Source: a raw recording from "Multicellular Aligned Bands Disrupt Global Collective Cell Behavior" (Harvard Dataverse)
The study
The authors confine primary pig aortic valve interstitial cells (cell type inferred from the paper; files are unlabelled) to microcontact-printed circular collagen islands, nominally 400 µm across, on polyacrylamide gels of about 20 kPa, and study collective cell behaviour there. Other experiments include time-lapses and calcium depletion.

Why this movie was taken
It is one of many untreated islands imaged about daily on culture days 1-4, to record islands in standard medium (DMEM, 10% FBS). In the name, 25-2 marks one of two islands cropped from one camera field. Grey is 10x phase contrast, about 1 µm per pixel (inferred); there is no fluorescent marker. There are four frames: 0.0 h (day 1, about 24 h after seeding), 27.4, 50.8 and 80.1 h. Medium was reportedly changed every 48 h, and a caspase dye, not shown, added before imaging. Single cells cannot be followed between frames. The island was relocated and cropped each day, so focus, contrast and position vary; any black margin is outside the camera field. Each frame was divided by its smoothed background, then given one fixed contrast.

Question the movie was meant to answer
How, if at all, do the cells' arrangement and the island's appearance differ from day to day?

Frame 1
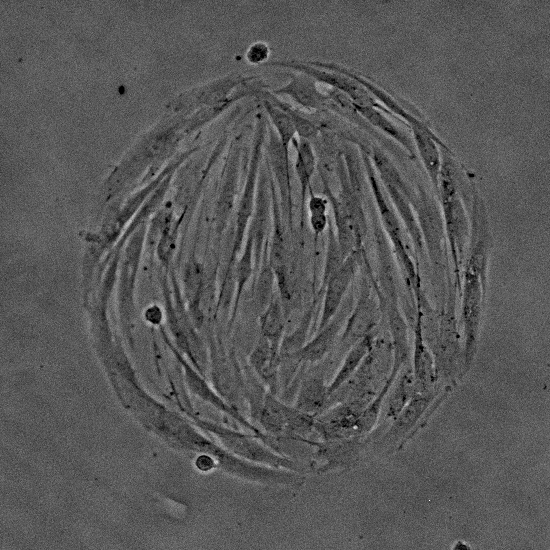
The system is a small, confined sheet of cells, probably porcine aortic valve interstitial cells, the fibroblast-like cells that maintain valve matrix. They grip the printed collagen through integrins, pull on the gel with actomyosin and are coupled to neighbours by cell-cell junctions. Bare polyacrylamide offers no adhesion, so the collagen edge is their boundary. In other work, substrates this stiff favour a contractile, myofibroblast-like state, and elongated cells in confinement align with each other and with the edge. Daily imaging asks whether this arrangement holds, reorganises or fails as the cells divide, pull and die.

About a day after seeding, the cells have already spread into a nearly continuous, thin layer that fills the disc. Rim cells bend along the boundary, while interior spindles run roughly parallel across the island and converge like a fan close to one edge. A circle cannot satisfy both edge alignment and a single interior axis, so such a focus is expected; the opposite side is less orderly, with broader cells. A few rounded, haloed cells sit on or beside the layer. The paired one could be a late division, but rounded cells could also be dying or loosely attached, and without the caspase signal I cannot tell.

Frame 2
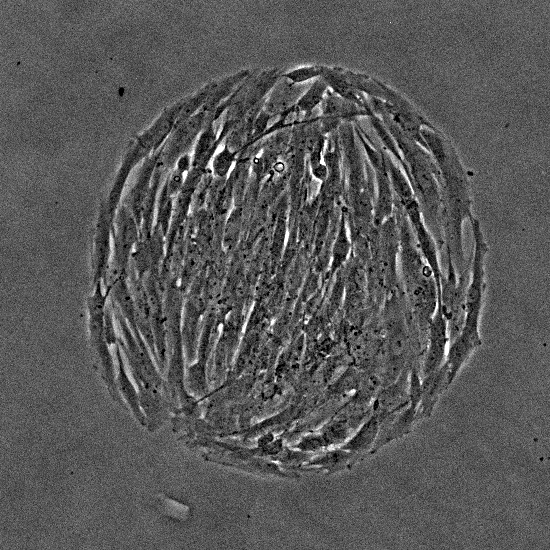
The cells are packing more tightly while keeping their shared alignment, so the layer still holds its disc rather than failing. Interior cells look narrower, lying side by side with about a fifth more cell borders across the axis than on day 1. That axis has turned by only some 5-10°, and the fan's focus has moved about 65 µm along the rim in the same sense, so cells still shift as they crowd. Division probably supplied the extra cells, with neighbours aligning one another by contact. Stronger contrast at cell borders says little about thickness, because a fixed mark on the gel also shows about twice the contrast.

Along the flanks, cells form a distinct circumferential band. At both ends of the axis the band is looser: interior cells run into the edge at a steep angle and some reach the rim obliquely, so they pull on it nearly along their length. The outline has short, straight or slightly concave stretches between small points, as expected if cells pull inward between adhesions, yet the island has not measurably shrunk. A few long, thin processes cross the alignment, probably from cells lying on top. The conspicuous haloed cells are gone, whether respread, detached or washed away. Dark granules stand out more, but with the higher contrast I cannot say that they increased, and they do not show death.

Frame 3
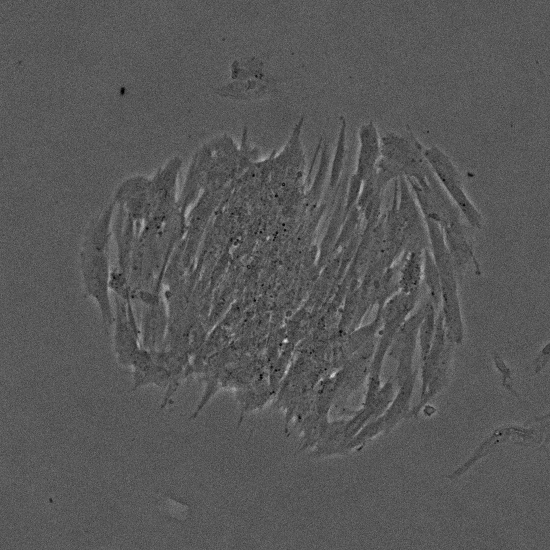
The sheet has lost its hold on much of the boundary and pulled inward, mainly along the cells' shared axis. At both ends of that axis, where interior cells had met the edge steeply, the rim cells are gone and the edge has receded by up to 60-70 µm into concave arcs between tapered processes; the flanks remain near their former limits, and the layer has lost about a fifth of its area. This fits actomyosin tension, transmitted along aligned cells, exceeding rim adhesion; the processes are probably anchored tips or retraction fibres. In other work, confined rat fibroblasts on soft posts also draw inward, a tendency tied to contractility and cell-cell adhesion (PMC8478414). A small patch of cells straddles the former rim, either left behind by a tear or newly arrived.

The interior remains aligned, its axis turned by only about another 10°, so the collective contracted without becoming disordered. Gaps are conspicuous between cells near one flank, suggesting weakened neighbour contacts. Rim-cell death, loss of the collagen print or shear at a medium change could also contribute, and daily sampling hides whether failure was sudden.

The day-2 packing therefore preceded partial failure. Elongated cells now outside the disc also show that the surrounding gel is not fully non-adhesive; they may be escapees or arrivals from elsewhere. The fainter borders may partly reflect focus.

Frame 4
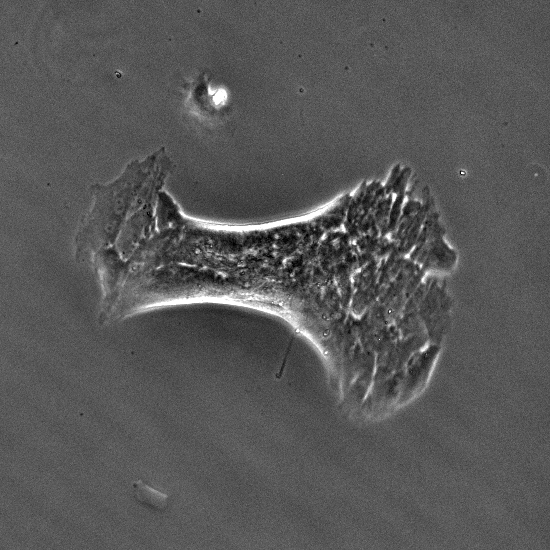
The sheet's partial retraction has become a collapse through its middle: the cells have drawn in from both failed edges to a waist of about 80 µm, near a third of its earlier width, and cover about half their day-2 area. The smaller flank still holds near its former limit, while the larger has slipped inward by some 20-30 µm and both grip a shorter arc. The collapse follows the old alignment axis, as expected if actomyosin tension along aligned cells overcame their matrix adhesions.

The two smooth, concave edges suggest a cohesive tissue stretched between anchors. Their strong halos fit a thickened margin, possibly lifted off the gel. Fine texture in the narrowest part of the neck now runs along the bridge, nearly across the old axis, so tension has probably redirected cells or matrix there; the larger flank keeps the original alignment. A lone straight process still points outward parallel to the old axis, probably a retraction fibre.

Because the bridge stayed intact, cell-cell cohesion outlasted substrate grip here, weakening my suggestion of failing neighbour contacts. Near the failed edge a very bright, rounded body sits beside a spread patch of cell, roughly 35 µm further in than the patch of the previous frame. If it is the same group, it has moved over vacated ground, so some adhesion persists there, and one cell may be rounding or dying; its identity cannot be traced. The outlying cells are gone. Whether collapse was gradual or abrupt is unknown.

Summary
Fibroblast-like cells, inferred to be porcine valve interstitial cells, grip printed collagen and pull against it and one another; the layer keeps its shape while adhesion balances contraction. At 0 h they formed a thin, nearly continuous disc, with rim cells following the boundary and interior cells fanning from near one edge. By 27 h they were packed more tightly on nearly the same axis, with a circumferential band that was distinct along the flanks but looser at the ends of the axis, and the layer still held. By the third frame (labelled 53 h; listed as 50.8 h), the sheet had pulled away at both ends of that axis by up to 60-70 µm, leaving concave edges and tapered processes, while the flanks held. By 80 h it was a cohesive bridge between two flanks, covering about half its day-2 area, its waist about a fifth of the original diameter. Actomyosin tension along aligned cells exceeding their adhesion probably explains this, but force, adhesion and death were not measured, and daily frames cannot show when or how fast each failure occurred.

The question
The movie answers this clearly for this island: arrangement and appearance both changed greatly. Cells packed more closely between 0 and 27 h without losing their alignment or disc shape. By the third frame two opposite edges had retracted while the interior stayed aligned, its axis having turned by only about 15° since day 1, and by 80 h the disc had become a narrow-waisted bridge, with fine texture in the neck running nearly across the old axis. The outline changes far exceed what focus or cropping could produce; changes in border contrast and granularity are not established, because optical contrast itself changed. Three other untreated islands also developed a shared axis and by 80 h had opened at one or both of its ends, but none collapsed, so the site of failure looks typical and its extent here does not. The movie only partly addresses mechanism.

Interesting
First, the sheet failed at the ends of its axis, where interior cells ran steeply into the edge, and held where they ran beside it, although many outermost cells at the failing ends still followed the rim. The three other islands opened at axis ends too. Alignment may set where edges detach. The pattern is clear, its cause moderately likely. Traction microscopy, elliptical islands that impose the axis, and myosin inhibition would test it.

Second, texture in the neck turned nearly across the original axis. Cells or matrix may realign with tension between the remaining anchors, or collapse may have folded the layer. I am moderately sure of the turn, unsure of its source. Frequent imaging with actin, nuclear and collagen labels, including confocal depth, would separate these.

Third, a small cell patch straddled a failed edge, near the day-1 fan focus, and a similar group lay about 35 µm further in a day later. If torn from the sheet, cell-cell cohesion failed there before adhesion; if it then crept inward, the vacated ground was still adhesive, which would argue against complete loss of the collagen print. It could instead be newly arrived cells. My confidence is low. Labelled collagen, cadherin imaging and continuous tracking would test it.

